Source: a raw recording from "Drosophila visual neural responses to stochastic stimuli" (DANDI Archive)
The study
The authors manipulate single cell types in the fly's motion-detection circuit, for example by altering ion channel expression, and image the direction-selective T4 (light edges) and T5 (dark edges) cells, to ask how the timing of their inputs relates to speed tuning. T4 receives excitation from Mi1 and Tm3 and inhibition from Mi4 and the amacrine cell CT1.

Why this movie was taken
It belongs to the flies with synaptic output of CT1 blocked by tetanus toxin; other files are different manipulations and genetic controls. Optic lobe of a living female; T4 and T5 express GCaMP6f (brighter when calcium rises). Left: fluorescence, fixed contrast. Right: dF/F against each pixel's 25th percentile, -37.4% (black) to +243.9% (white). 195 frames, 0 to 59.69 s, 4 raw frames averaged each (about 0.31 s, taking 13 Hz as the true rate); only the first 780 of 12762 raw frames. The session used visual stimuli, but what was shown and when is not stored. Stored frames appear motion-corrected, so black margins and jumps can occur; horizontal stripes or uniform flicker are probably stray stimulus light. No scale; orientation may be rotated or mirrored.

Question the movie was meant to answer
With CT1 output blocked, does calcium in T4 and T5 cells change during the session, where and when?

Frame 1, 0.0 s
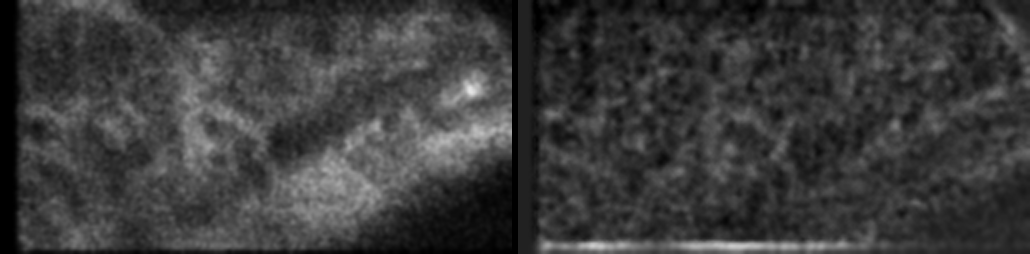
T4 and T5 are the fly's first direction-selective neurons. T4 dendrites in the innermost medulla compare signals from neighbouring points in visual space for light edges, and T5 dendrites in the first lobula layer do so for dark edges. Their axons sort by preferred direction into four lobula plate layers. From other work, CT1 is a single wide-field, GABAergic amacrine cell per optic lobe, whose electrically isolated terminals inhibit T4 and T5 column by column. Delayed inhibition on one side of the dendrite helps veto motion in the wrong direction. Tetanus toxin cleaves synaptobrevin, so CT1 should release little transmitter. T4 still has Mi4 inhibition, so the block need not abolish its selectivity but could make responses larger, longer or less selective.

At the start, T4 and T5 neurites show no clear calcium response. Resting GCaMP6f fills an oblique band of neuropil, with one especially bright spot beside it and a dimmer meshwork beyond a dark lane; which of these are dendritic or axonal layers I can't assign. The dF/F is low and finely mottled, as expected from noise around baseline, with only faint streaks along the band. The bright strip at the edge is probably a motion-correction artefact, not activity.

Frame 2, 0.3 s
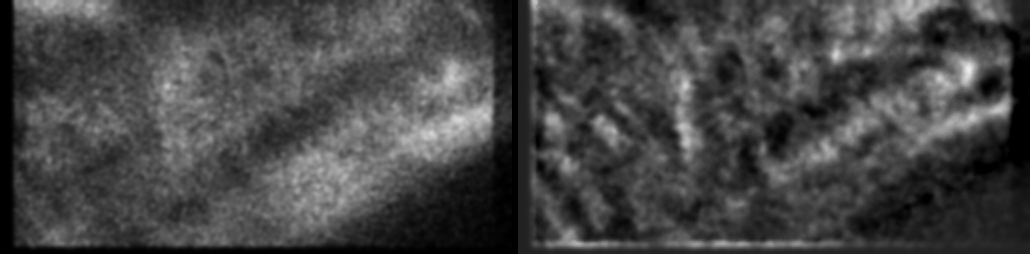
T4 and T5 show no local calcium rise that can be separated from a jump of the whole image. The brightest spot, the oblique neuropil band and the dark lane all shift together in one direction, the fine meshwork blurs, and an empty margin opens on the side they moved away from. In dF/F, the bright spot gains a bright patch at its new position and a dark hole at its old one, and the band brightens along one edge. A displaced structure leaves paired gains and losses like these, whereas calcium entry would brighten neurites in place.

The fly is alive, so muscle contraction or a postural adjustment may have pushed the brain and upset the alignment; an alignment error alone could do the same. Once the shift is allowed for, the neuropil as a whole, dark lane included, is also modestly brighter than in the first moment. So broad a change could be a focus change or weak calcium spread across many T4 and T5 cells, and this interval says nothing clear about how they behave without CT1 output.

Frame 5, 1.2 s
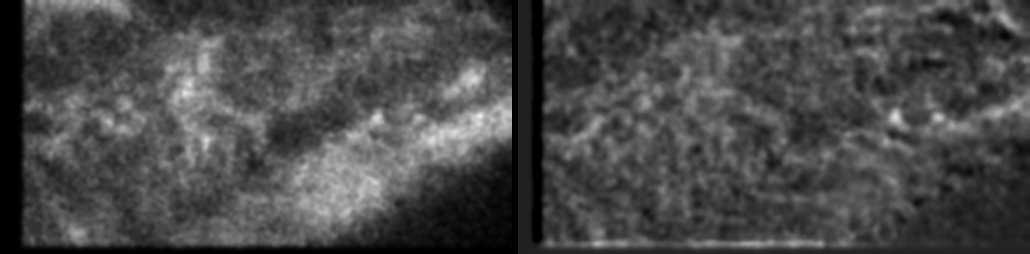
T4 and T5 neuropil is brightest now across most of the field, without one group standing out as a clear calcium response. The vertical neurite streak and the patches beside it, bright in dF/F at 0.6 s, lose their sharp edges as the tissue returns towards its starting position, which fits displaced resting GCaMP6f. Displacement does not explain everything, though: with the shift allowed for, the vertical column and the meshwork beside it stand about 50% above baseline at 0.9 and 1.2 s, while much of the remaining tissue gains less.

The imaged field's edge shifts out and back with the neuropil by a similar amount, which points to faulty motion correction, though a real twitch may have triggered it. The broad gain could come from a change in focal depth, or from many T4 and T5 cells responding weakly as the session starts; four of five other recordings in this dataset also brighten briefly in their first second or two. The dark space outside the tissue does not brighten with it, so stray light is an unlikely cause.

Two small spots stand out where the oblique band meets the dark lane. They could be local calcium in a few neurites, but dark streaks nearby suggest leftover misalignment or a slight focus change. Nothing here reveals an effect of blocking CT1.

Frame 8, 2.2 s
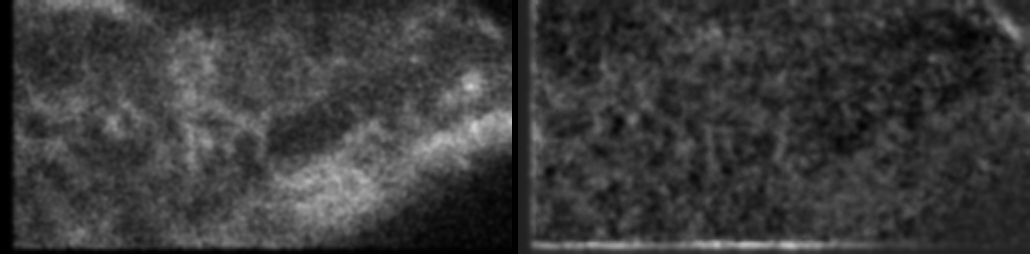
T4 and T5 settle from their broad early brightening towards a low, fairly even calcium level, with no sustained response in any neurite. Fluorescence across the neuropil falls by roughly a fifth between 1.2 and 2.2 s, most strongly in the vertical column and the meshwork beside it. The two spots beside the dark lane largely fade by 1.5 s, leave a faint trace at 1.8 s and are gone by 2.2 s, and a small fleck elsewhere in the meshwork lasts only one frame. GCaMP6f can report a real calcium transient lasting under a second, but the spots fade as the field shifts back, so displacement or a focus change is more likely.

A shared fall in calcium is possible, for example as a response to the session's start dies away. The dark lane dims too, so recovering focus may contribute; the space outside the tissue stays constant, which argues against stray light.

No obvious spontaneous bursting follows here with CT1 output blocked, perhaps because T4 and T5 still need excitatory input to drive them. A steadily raised resting calcium would be invisible in dF/F, and no control is shown.

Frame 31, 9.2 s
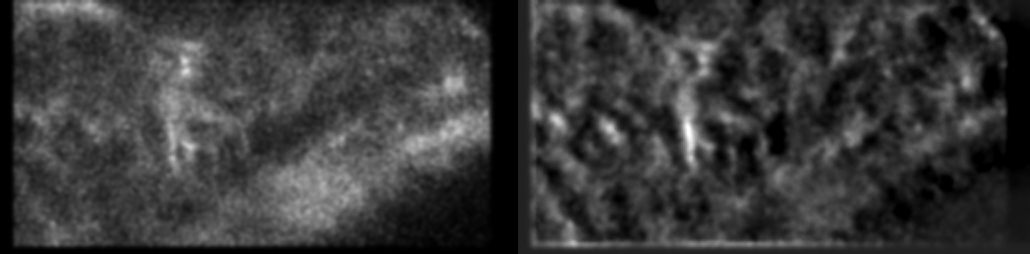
T4 or T5 neurites in the vertical column begin to brighten after about six mostly quiet seconds, probably as calcium enters a few cells. The column rises at 8.6 s, just before the largest shift of the tissue, and stays about 35-45% above its resting level at 8.9 and 9.2 s once the shift is allowed for. Neighbouring meshwork and the dark lane change much less, so displacement alone cannot explain it. The branching neurite also looks sharper in raw fluorescence, so a change in focal depth may add something.

The paired bright and dark dF/F patches elsewhere at 9.2 s are displacement: tissue and the edge of the imaged field have shifted together.

Earlier, the brightest spot swells at 5.5 s and subsides by 6.8 s. The curved strip of neuropil around it brightens too, by about 30-50%, while the column and lane hardly change; a weak calcium rise there is as likely as a brief focus change. A scattered brightening at 7.7 s lasts one frame. Otherwise T4 and T5 stay low and even, which argues against continuous spontaneous bursting after the CT1 block.

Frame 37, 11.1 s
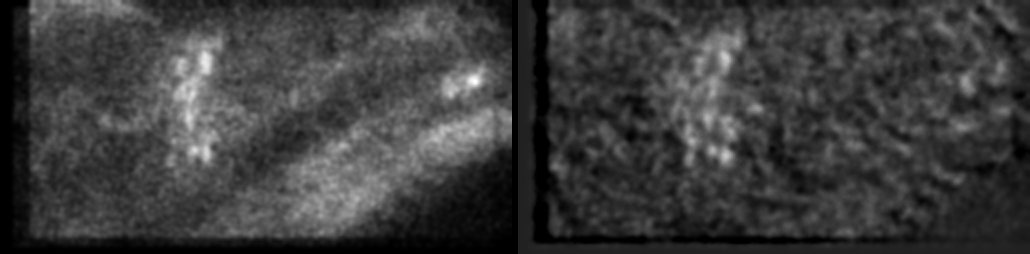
A small group of T4 or T5 neurites in the vertical column shows its strongest calcium rise so far. After easing at 9.8 s the column climbs again, from about a third above baseline at 10.2 s to about 60% at 11.1 s. Until 10.8 s the tissue stays displaced, and the bright streaks along the oblique band's edges are misalignment. At 11.1 s the field returns close to its usual position and most of the dF/F goes back to fine mottling, yet the column stays bright in both raw fluorescence and dF/F, as a cluster of small spots without matching dark patches.

The bright spot had already sharpened at 10.5 s, suggesting that focus had largely recovered, so a real calcium rise is the better reading of the column's brightness, with some residual focus difference possible.

The spots are probably varicosities or fine branches of a few cells receiving excitation, perhaps from a visual stimulus. The surrounding neuropil stays near baseline, so blocking CT1 has not made activity spread throughout T4 and T5. Without a control, its effect on this response is unknown.

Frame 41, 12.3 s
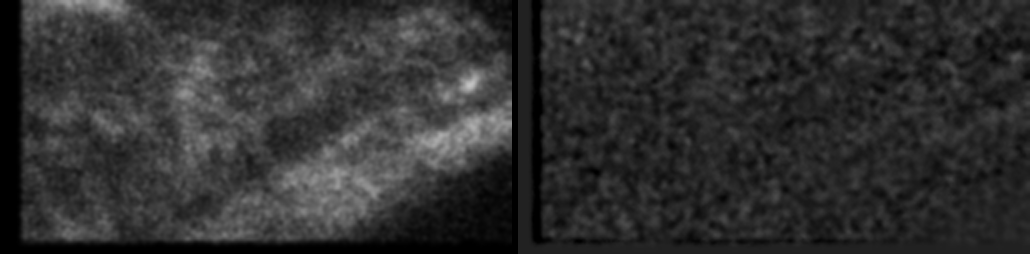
T4 or T5 neurites in the vertical column lose their calcium over about a second, leaving the tissue near baseline. The column holds its peak, roughly 60% above rest, through 11.4 s, is still about two thirds as bright at 11.7 s, and by 12.0 s most of the excess is gone. A small separate spot beside it brightens and fades with it, and by 12.3 s only the column's faint resting GCaMP6f remains.

The spots stay bright in place when the remaining few pixels of shift are allowed for, and no dark patch matches them, so calcium in a few excited cells is the likeliest cause. They probably lost their drive about two seconds after the second rise began and cleared their calcium, at a pace GCaMP6f can follow. The tissue is still settling until about 12.0 s, and the coarse patches elsewhere, including a diffuse gain in the far corner, probably come from that movement; focus may therefore have sharpened the spots.

The clean return shows no lingering activity here, but whether CT1 output would have shortened the episode cannot be judged.

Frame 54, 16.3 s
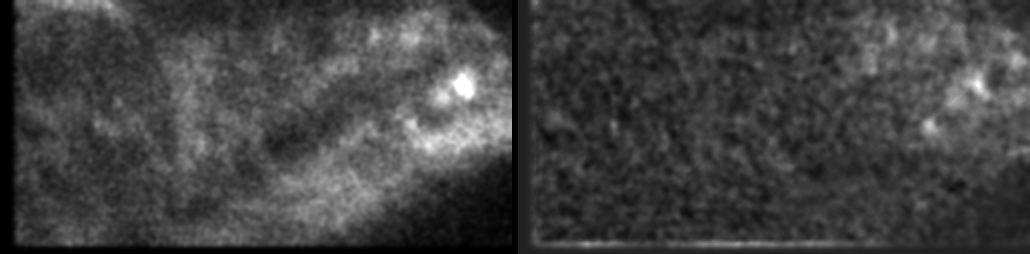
T4 or T5 neurites in different places now brighten in turn, which is strong evidence for real calcium responses. From 12.6 s, and most strongly at 12.9 s, a row of discrete spots lights up obliquely from the meshwork beyond the vertical column across the column's upper part, in raw fluorescence as well as dF/F. The field has barely shifted and the spots have no matching dark patches. They weaken by 13.5 s and are nearly gone by 14.2 s. At 15.7 s the column brightens moderately, then dims by 16.3 s as the brightest spot, its small neighbour and the arc of neuropil around them rise instead.

The field is displaced at 15.7 s and slightly at 16.3 s, and a dark patch beside the brightest spot shows some misalignment. Yet the arc's gain, 60-80% once the shift is allowed for, is too large and local to be displacement.

Probably a visual stimulus excites different retinotopic or directional groups in succession. Responses here remain local and brief despite the CT1 block, though without a control their size and duration cannot be judged.

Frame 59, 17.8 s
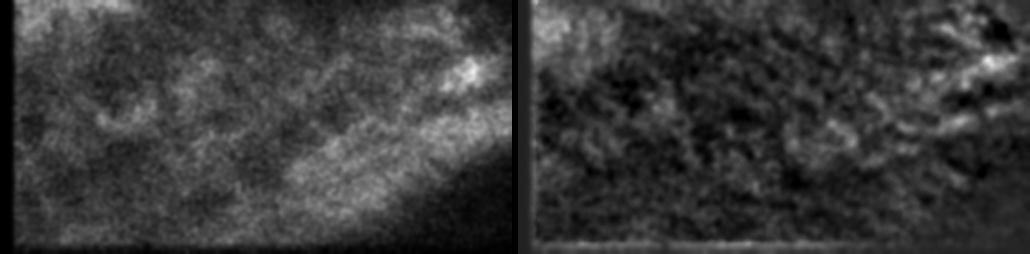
T4 or T5 neurites around the brightest spot reach a brief peak, then clear their calcium over about a second. At 16.6 s the spot, its small neighbour, the adjoining end of the oblique band and the rest of the arc are all brighter in raw fluorescence and dF/F, the arc and spot roughly doubling, with little matching darkening. About two thirds of the gain remains at 16.9 s and about 40% at 17.2 s, and the remainder is still fading at 17.5 s. GCaMP6f's own decay could account for much of this tail, so excitation probably ended near the peak and these cells cleared their calcium promptly despite the CT1 block. The field shifts only slightly between 16.3 and 16.6 s, so focus may have added a little.

The change at 17.8 s is different. Alternating bright and dark streaks follow the band and dark lane, the bright spot stretches and the vertical column breaks up, as displacement with a focus change would cause. The diffuse gain growing in the far corner could be calcium, but brighter neuropil moving into view is likelier, because it appears when the tissue shifts that way.

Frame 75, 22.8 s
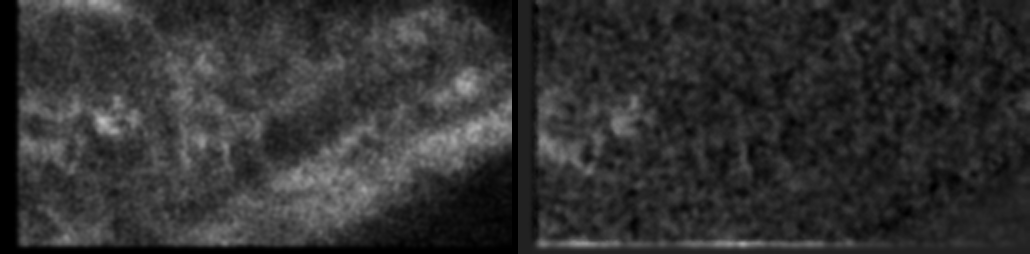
A new group of T4 or T5 neurites takes up calcium in the far meshwork, after several quiet seconds. The displacement streaks along the oblique band weaken from 18.8 s and have largely gone by 20.3 s. The far-corner gain is already lost at 18.8 s, as the field shifts again, so it still reads better as moved tissue than as calcium. At 21.2 and 21.8 s T4 and T5 sit at an even baseline, so the earlier responses left no lingering activity despite the CT1 block.

The new rise starts at 22.2 s as a small patch where the meshwork meets the field's margin, on the far side of the vertical column from the band. By 22.8 s it has reached inward: a compact cluster and neighbouring branches there brighten in raw fluorescence and dF/F. The field shifts slightly and the brightest spot dims, so focus may contribute, but the band shows few paired gains and losses. The inward order suggests excitation moving across neighbouring columns, perhaps with a visual stimulus, although a patch at the margin alone would be weak evidence.

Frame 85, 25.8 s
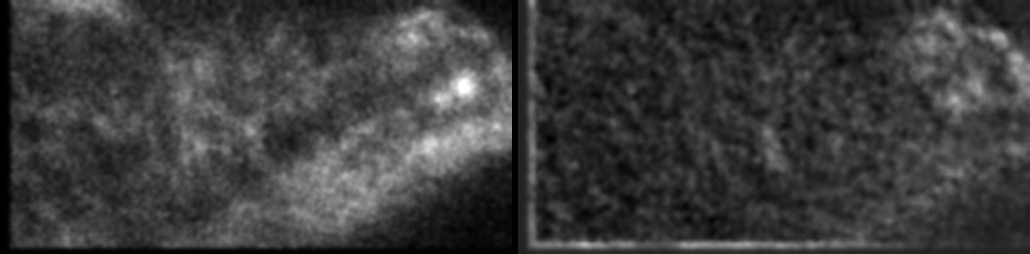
A compact group of T4 or T5 neurites gives the clearest calcium response yet, then activity appears in a separate group. In the far meshwork, the weak rise at 22.8 s becomes two clusters of discrete spots by 23.4 s, their dF/F approaching the top of the scale. They dim by 23.7 s and are essentially back to baseline by 24.3 s. The same clusters are bright in raw fluorescence with no matching dark patches, so the focus change I allowed for at 22.8 s cannot explain most of this.

After a quiet second, the brightest spot, its small neighbour and the surrounding arc of neuropil rise by 25.8 s, as near 16.3 s. The field shifts slightly, and the streak at the vertical column may be misalignment.

Probably a visual stimulus, perhaps a moving edge, excites different retinotopic or directional groups in turn. With CT1 blocked, the first response still clears within about a second, so other inhibition or the loss of excitation suffices to end it.

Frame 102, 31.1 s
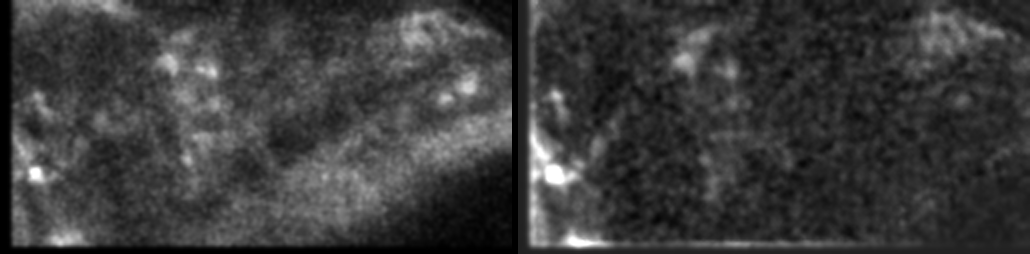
T4 or T5 neurites around the brightest spot reach a strong, sustained calcium response, and as it ends a separate group becomes active. The arc of neuropil there roughly doubles its fluorescence by 26.2 s and holds until about 27 s, in raw fluorescence and dF/F with little matching darkening. It then declines gradually; by 30.2 s the brightest spot is almost at baseline, but the outer part of the arc is still about 30% up. These cells stay elevated for about four seconds, so the one-second clearance I stressed at 25.8 s does not hold for every group. Longer excitation could explain this. Weakened inhibition could too, but without a control or stimulus times it cannot be credited to the CT1 block.

At 30.2 s faint spots appear in the far meshwork near the field's margin, and a compact cluster there is intensely bright by 30.8 s, nearer the margin than the clusters of 23 s. At 31.1 s, as it starts to fade, spots in the upper vertical column rise, and the outer arc brightens again by about half. Gains right at the margin are less trustworthy. Still, discrete new spots in raw fluorescence favour real calcium, probably from a stimulus reaching one retinotopic or directional group after another.

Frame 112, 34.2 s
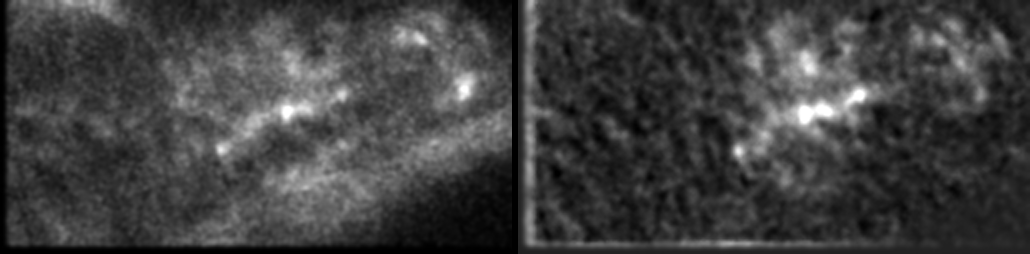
T4 or T5 calcium now travels across the neuropil in sequence, the best evidence yet for a retinotopic sweep. The far-meshwork cluster, at its brightest at 30.8 s, has fallen to less than half by 31.7 s. Spots meanwhile light up along the vertical column, its upper part peaking at about 31.4 s and its lower part at 32.0 s, and the activity shifts towards the column's arc side. A short chain of spots between column and arc appears at 32.3 s and is brightest at 32.6 s, when the column is nearly dark. Raw fluorescence shows the same handover with little displacement. A moving edge exciting neighbouring columns in turn would explain this, though no stimulus record confirms it.

Each group is bright for one to one and a half seconds and the tissue is close to baseline by 33.5 s, so the CT1 block leaves localised, brief responses intact.

At 34.2 s an oblique row of spots flares beside the dark lane, more than doubling its fluorescence, with the meshwork above and the arc. The field shifts only slightly, and the row has no dark counterpart once this is allowed for. The coarse mottling may reflect movement or focus, but the row is almost certainly calcium.

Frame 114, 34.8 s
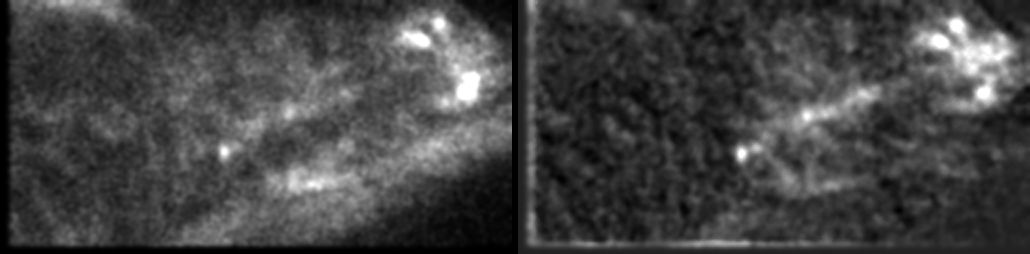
Excitation passes from the T4 or T5 neurites beside the dark lane to those in the arc around the brightest spot. The oblique row declines steadily in place, to about 80% of its peak by 34.5 s and two thirds by 34.8 s, while the arc climbs from about half above baseline to well over double. The arc's spots and the tissue between them brighten in raw fluorescence and dF/F without comparable dark patches, so displacement cannot explain the gain.

One spot at the row's end stays bright. A short streak within the oblique band, across the dark lane from the row, brightens with the arc, by about 50% in raw fluorescence by 34.8 s. The groups therefore overlap in time, and the streak may be another part of the same cells or a second layer driven by the same stimulus.

The arc also rose near 16.3 and 25.8 s, but without this streak; probably visual drive excites it repeatedly, although no stimulus times confirm this. With CT1 blocked, one group still quiets as another responds, but whether the arc's response is enlarged cannot be judged.

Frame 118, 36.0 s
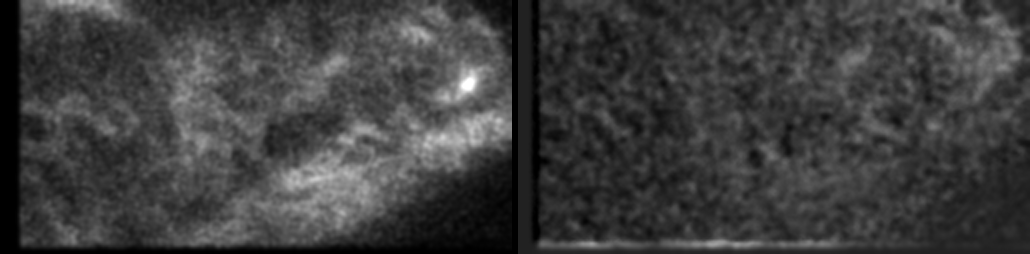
T4 or T5 neurites around the brightest spot reach their calcium peak at 35.1 s, then lose most of it within a second. The tissue between the arc's spots brightens most, almost tripling, suggesting many fine branches are excited together. The arc and the brightest spot are still strongly raised at 35.7 s, and at 36.0 s roughly a third of the arc's gain is left. The streak within the oblique band peaks with the arc and fades with it, as cells sharing the same drive would. The oblique row dims ahead of them: only its end spot stands out at 35.4 s, and that is gone by 35.7 s. This extends the handover seen at 34.8 s and fits excitation leaving one group before the next.

The step at 36.0 s is less clean. The field shifts a little and the dark lane and band look briefly sharper, so a change in focus may exaggerate the fall.

The arc stays above half its peak for about 1.5 s here and for about three seconds or more after 25.8 s. Partly different branches lit up on the two occasions, so its duration probably reflects different drive, although the stimulus is unknown.

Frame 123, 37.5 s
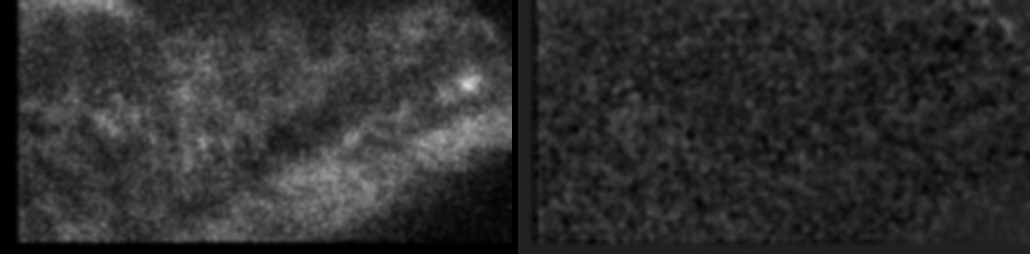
T4 and T5 finish clearing calcium and settle at an even baseline, with no group newly excited. The arc around the brightest spot, which still holds about a third of its peak gain at 36.0 s, fades over the next two frames and is essentially at rest by 36.9 s. The brightest spot also dims in raw fluorescence by 36.6 s and then holds steady, and the streak within the oblique band goes with it. Probably excitation had already ended and the last GCaMP6f signal was decaying, although a small focus change may have contributed. Paired bright and dark streaks near the field's corner at 36.3 and 36.6 s look like displacement.

The sharply textured band at 36.0 s smooths by the next frame, so that view was probably a brief excursion in focus. Because the arc stays low afterwards, most of its fall was probably a real loss of calcium.

With CT1 blocked, these cells again return to rest without lingering or spreading activity, though a raised resting level would not show in dF/F.

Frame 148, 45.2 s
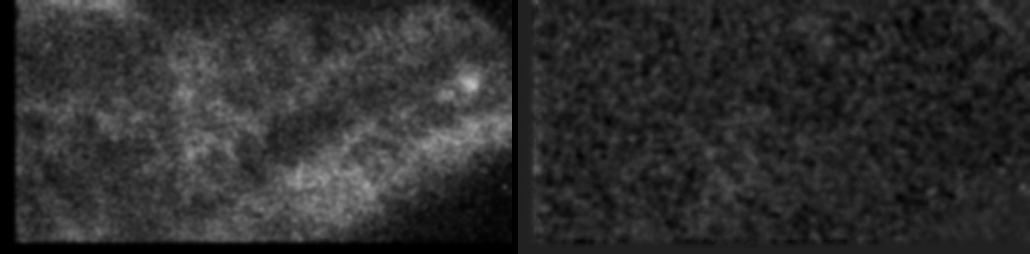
T4 and T5 stay at rest for nearly eight seconds, with no neurite group showing a convincing calcium rise. From 37.5 s the arc, vertical column and far meshwork keep only their resting GCaMP6f, and dF/F stays finely mottled. The lines at the field's margins come from small alignment shifts. At 45.2 s the lower column looks slightly crisper, with a faint dF/F haze about 10% above baseline. That is small, but it stands out from the very steady level of the preceding seconds, so a few neurites may be starting a weak response.

With CT1 blocked, T4 and T5 can therefore remain quiet for long periods, so the earlier responses probably needed excitatory drive, and either the stimulus paused, held still or did not suit these cells. The arc rose near 16, 26 and 34 s, yet it stays at baseline throughout this stretch, without even a brief response. That weakens my 34.8 s suggestion that it is driven repeatedly, at least at regular intervals.

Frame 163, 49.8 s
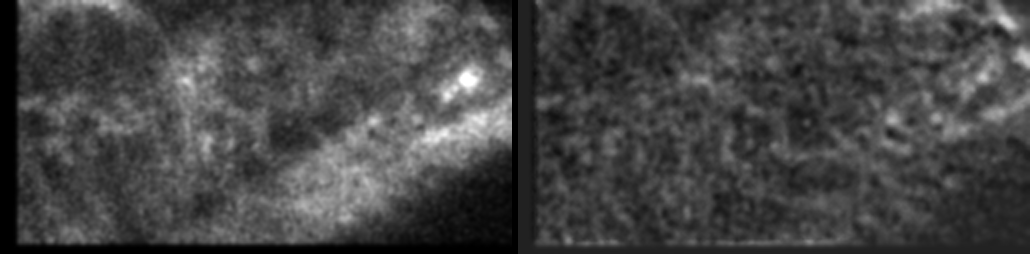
T4 and T5 end their rest with weak, local responses rather than staying quiet. The lower vertical column rises from 45.2 s, is brightest at 45.8 s at about 20-30% above baseline, and fades by about 47 s; the field hardly moves, so this is probably a small calcium rise in a few neurites. At 48.3 s a small patch between the column and the dark lane follows, about 60-70% up at 48.3 and 48.6 s in raw fluorescence as well as dF/F, shrinking to a faint spot by 49.2 s. It is probably a few weakly driven neurites. The haze along the band's outer edge at 48.3 s is better explained by slight tissue displacement.

From 49.5 s, and most at 49.8 s, the brightest spot, its small neighbour and the adjoining band brighten in raw fluorescence and dF/F. Here, though, the column and far meshwork brighten too, the whole field becomes coarsely mottled, and dark patches lie beside bright ones along the band, so movement or a focus change probably explains much of it. Only continued brightening in place would favour renewed excitation. Nothing yet suggests that the CT1 block has released widespread activity.

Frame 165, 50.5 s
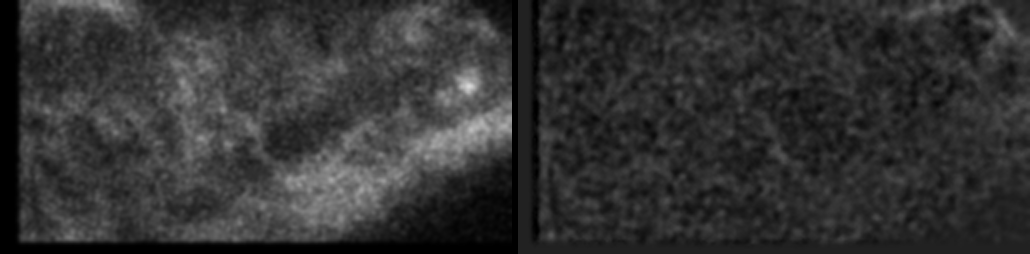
T4 and T5 neurites around the brightest spot do not go on to a sustained calcium response; they are near baseline again within two frames. At 50.2 s about half to two thirds of the gain in the arc, spot and vertical column remains, and by 50.5 s only about a tenth above baseline is left. The brightest spot and its small neighbour dim in raw fluorescence at the same pace.

The coarse mottling and the paired bright and dark patches along the band go first, by 50.2 s, and the column, far meshwork and arc then recover together. Such a shared recovery favours the brain moving or refocusing over excitation of one group of cells. A very brief calcium rise could be hidden within it, since GCaMP6f can fall this fast when a signal is small. The slight dimming at 50.5 s includes the dark lane, so it is probably not a drop in calcium.

Apart from that disturbance, T4 and T5 remain quiet with CT1 blocked.

